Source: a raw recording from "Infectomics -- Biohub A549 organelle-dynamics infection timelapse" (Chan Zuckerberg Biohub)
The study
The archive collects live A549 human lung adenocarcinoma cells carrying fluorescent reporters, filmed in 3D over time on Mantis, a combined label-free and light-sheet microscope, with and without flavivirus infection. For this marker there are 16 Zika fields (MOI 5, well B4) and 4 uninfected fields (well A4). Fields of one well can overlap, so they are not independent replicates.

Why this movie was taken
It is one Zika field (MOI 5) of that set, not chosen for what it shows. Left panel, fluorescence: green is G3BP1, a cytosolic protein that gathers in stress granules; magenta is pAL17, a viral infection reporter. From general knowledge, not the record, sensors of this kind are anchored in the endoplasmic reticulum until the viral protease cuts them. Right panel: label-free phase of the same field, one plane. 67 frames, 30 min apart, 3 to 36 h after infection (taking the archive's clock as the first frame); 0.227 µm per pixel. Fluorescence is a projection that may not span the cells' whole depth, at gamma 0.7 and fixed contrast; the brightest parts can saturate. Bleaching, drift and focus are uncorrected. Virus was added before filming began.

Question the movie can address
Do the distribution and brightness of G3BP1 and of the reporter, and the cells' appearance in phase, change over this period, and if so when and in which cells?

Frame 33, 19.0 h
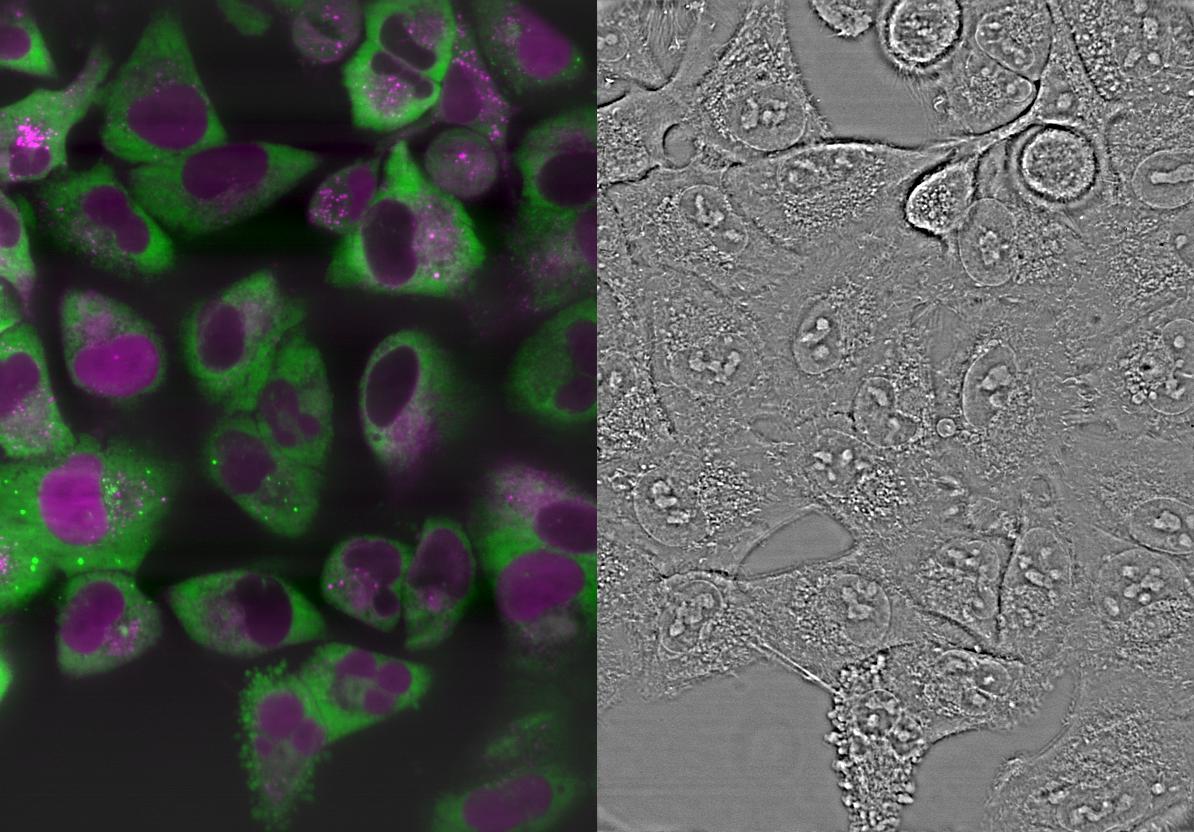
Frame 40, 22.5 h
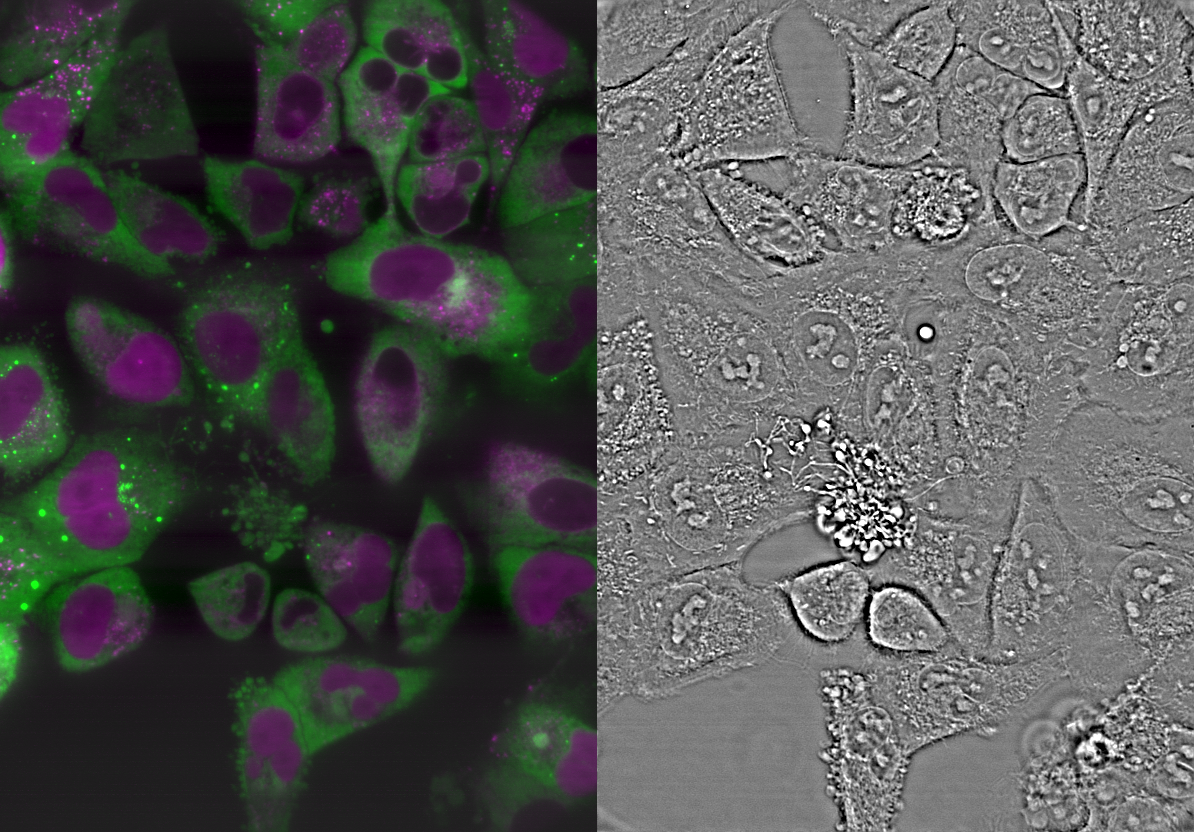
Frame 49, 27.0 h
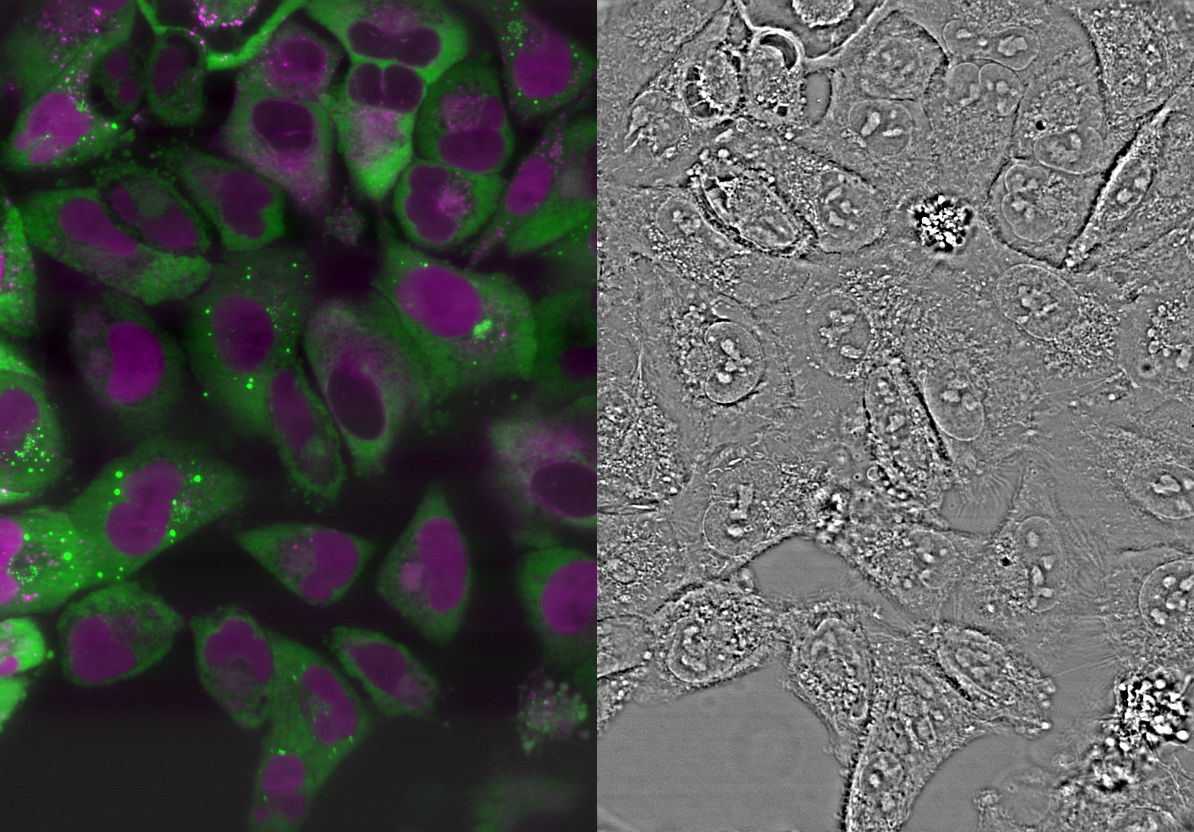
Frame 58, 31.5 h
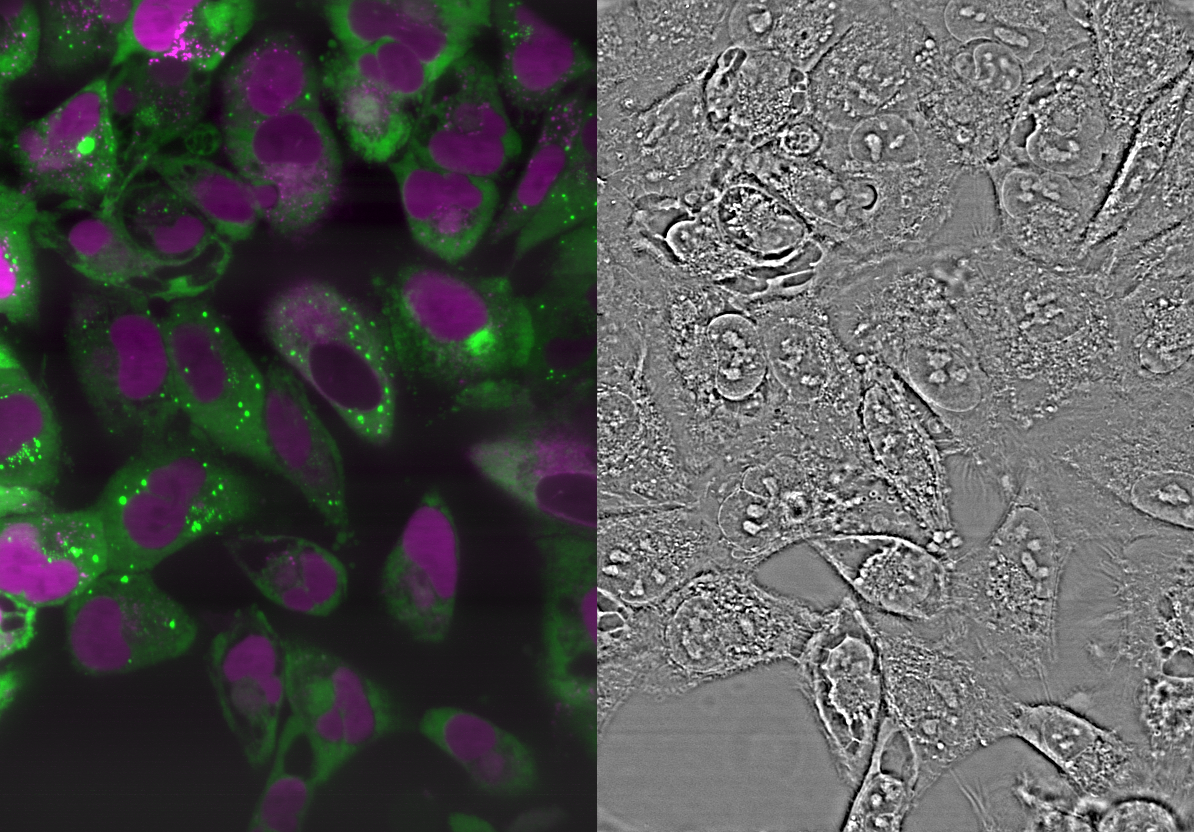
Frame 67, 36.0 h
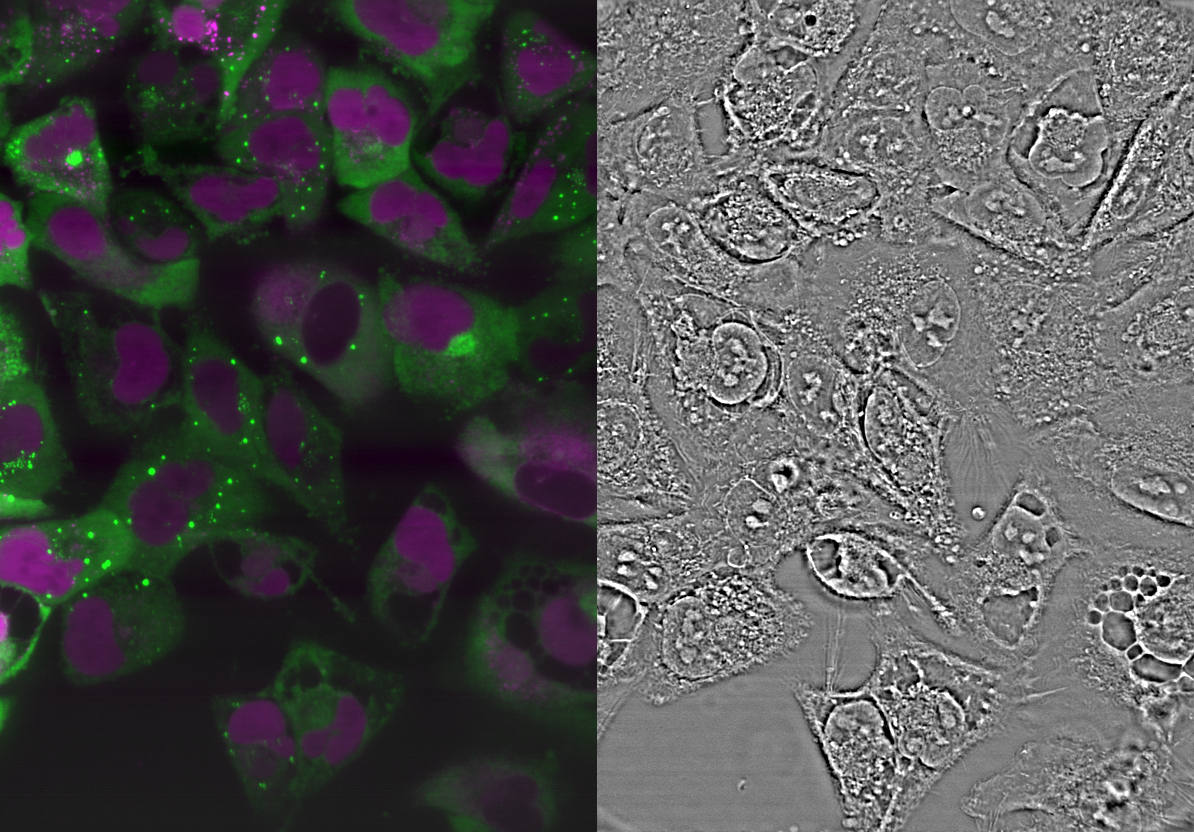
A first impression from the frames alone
A post-mitotic daughter appears to become enclosed by its neighbour and stays intact, a cell-in-cell candidate. Seen: a cell rounds at 19.5 h and divides by 20.5 h, and one daughter settles along a neighbour by 21.5-22.5 h. From about 27 h a dark oval outline separates it from surrounding G3BP1-containing cytoplasm. By 30-32 h it has a rounded phase outline, a crescent nucleus with pAL17 signal and small internal G3BP1 foci, inside strands of the other cell. It remains visible at 36 h without fragmenting, while a separate dark space in the host shrinks. Known: entosis and related live-cell engulfment occur in carcinoma lines and can be linked to rounding or division. Inference: infected A549 cells may internalise a living neighbour, and dark spaces here would then be entotic vacuoles rather than ER-derived ones.

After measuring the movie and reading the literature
"Cell inside a cell" is probably one vacuolated cell
What looked like an infected cell swallowed by its neighbour is probably one cell whose nucleus and the granular body beside it became separated from its own outer layer by a dark space, a change also followed in two other single cells of the same Zika-infected well.

No direct test of enclosure could be run: there is no 3D stack or membrane label. The judgement below is indirect and concerns one cell pair.

The first reader saw a newly divided cell become a rounded object with a bent nucleus, set in a dark outline within G3BP1-positive strands, and proposed that its neighbour had taken it in alive. The sequence is real. The mother is round at 19.5 h and divided by 20.5 h; one daughter settles beside a cell with an elongated nucleus, and its nucleus can be followed to 36 h. The dark space first shows at 26-26.5 h and G3BP1 foci at 28 h.

Engulfment is not supported. From 22.5 to 25.5 h, before any gap, the daughter already has its own thin, blebbing outer layer, and the gap opens inside it. By hand outlines the later ring encloses 265-355 square micrometres, like the whole daughter (294), while the core is 146; a 3-pixel error does not change that. The core holds about a third of the daughter's earlier G3BP1 signal, while the field mean fell 8%. The simplest reading is that the ring is the daughter's own periphery.

Two results go the other way. Where the daughter faces the supposed host, ring and host cytoplasm merge without a resolved border at frames 58-61, so ring area and signal may include host material. A ray test found more two-peak rays after the gap (6, then 13-17 of 36); nearby cells make it uninformative, but it does not help my case. Partial wrapping or overlap remains possible. The projection could produce a false ring; the single-plane phase shows the same gap, which argues against projection alone.

Two comparison cells in other Zika fields, followed from before the gap, became nested with no second nucleus entering. One stayed so; the other lost the space and refilled. They were picked by eye. They show a single cell can make this figure. I saw none in sampled frames of two uninfected fields, but one well per condition and a failed automatic count leave dependence on infection untested.

Zika-induced vacuolization, described as paraptosis-like and ER-derived, is known in other cells (primary paper unavailable). In A549 cells a microtubule cage surrounds replication vesicles and nucleus; that this keeps the core compact is my inference. Neither ER origin nor a cage is shown here. I put single-cell vacuolation at about 80% and entosis, known in other epithelial cells, near 8%. Orthogonal views from the original 3D stack would decide. Meanwhile, nested profiles here should not be counted as cell-in-cell without tracking back to before the gap.

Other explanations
(1) Entosis or engulfment by the neighbour, about 8%. For: recent division, close contact, rounded outline, unresolved border on the host side, more two-peak rays. Against: own rim before the gap, core too small and with too little G3BP1 to be the whole daughter unless it shrank and lost about two thirds, same figure in single cells.
(2) Overlap or partial wrapping seen in projection, about 9% as the main explanation. For: merged border at frames 58-61. Against: the gap is also in the single-plane phase image and opens inside the daughter's rim.
(3) Shrinkage of a dying daughter, gap extracellular, about 3%. For: blebbing at frames 40-46. Against: the rim lies outside the gap; no fragmentation.
(4) Within the best explanation, vacuoles from macropinosomes or endolysosomes instead of ER: not separable here without markers.

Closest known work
Nearest opened: PMC7508361 (passages), Zika in human myoblasts with strong vacuolization by electron microscopy, described as paraptosis-like and tied to ER dilatation. Same: Zika, vacuolated cells. Differs: other cells, fixed; nested geometry not described in the passages read.
PMC9555206 (passages): Zika-induced vacuoles in neural progenitors, called a signature of paraptosis and ER-derived on the basis of earlier work. Other cells.
PMC13288479 (passages): Zika and West Nile replication vesicles cluster on one side of the nucleus in A549 cells; a microtubule cage surrounds vesicles and nucleus. Same cell line; could explain a compact core; vacuoles not found in the passages returned.
PMC5505699 (passages): mitosis-driven entosis in adherent epithelial cells, precedent for the rejected reading; most internalised cells die.
PMC5470047 (Monel et al. 2017, not available): massive Zika vacuolization and paraptosis-like death, known here only through citations; probably the closest.
PMC10754076 (abstract only): perinuclear flavivirus replication compartments, live imaging.
Left as possibly new: only the nested geometry and the single case of its reversal.

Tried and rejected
Automatic count of dark holes in six movies: it boxed ordinary nuclei, gave mostly higher late values in controls than in Zika fields, and missed the obvious vacuole in field_B_4_003000; it cannot support an absence in controls. Ray test for one or two walls: two-peak rays rose from 6 to 13-17 of 36, against my reading on its face, but neighbours lie inside the sampled range. Line profiles: too crowded on the left side to count walls; only the lower-right lines are readable. Search for flavivirus cell-in-cell: nothing relevant, weak evidence.

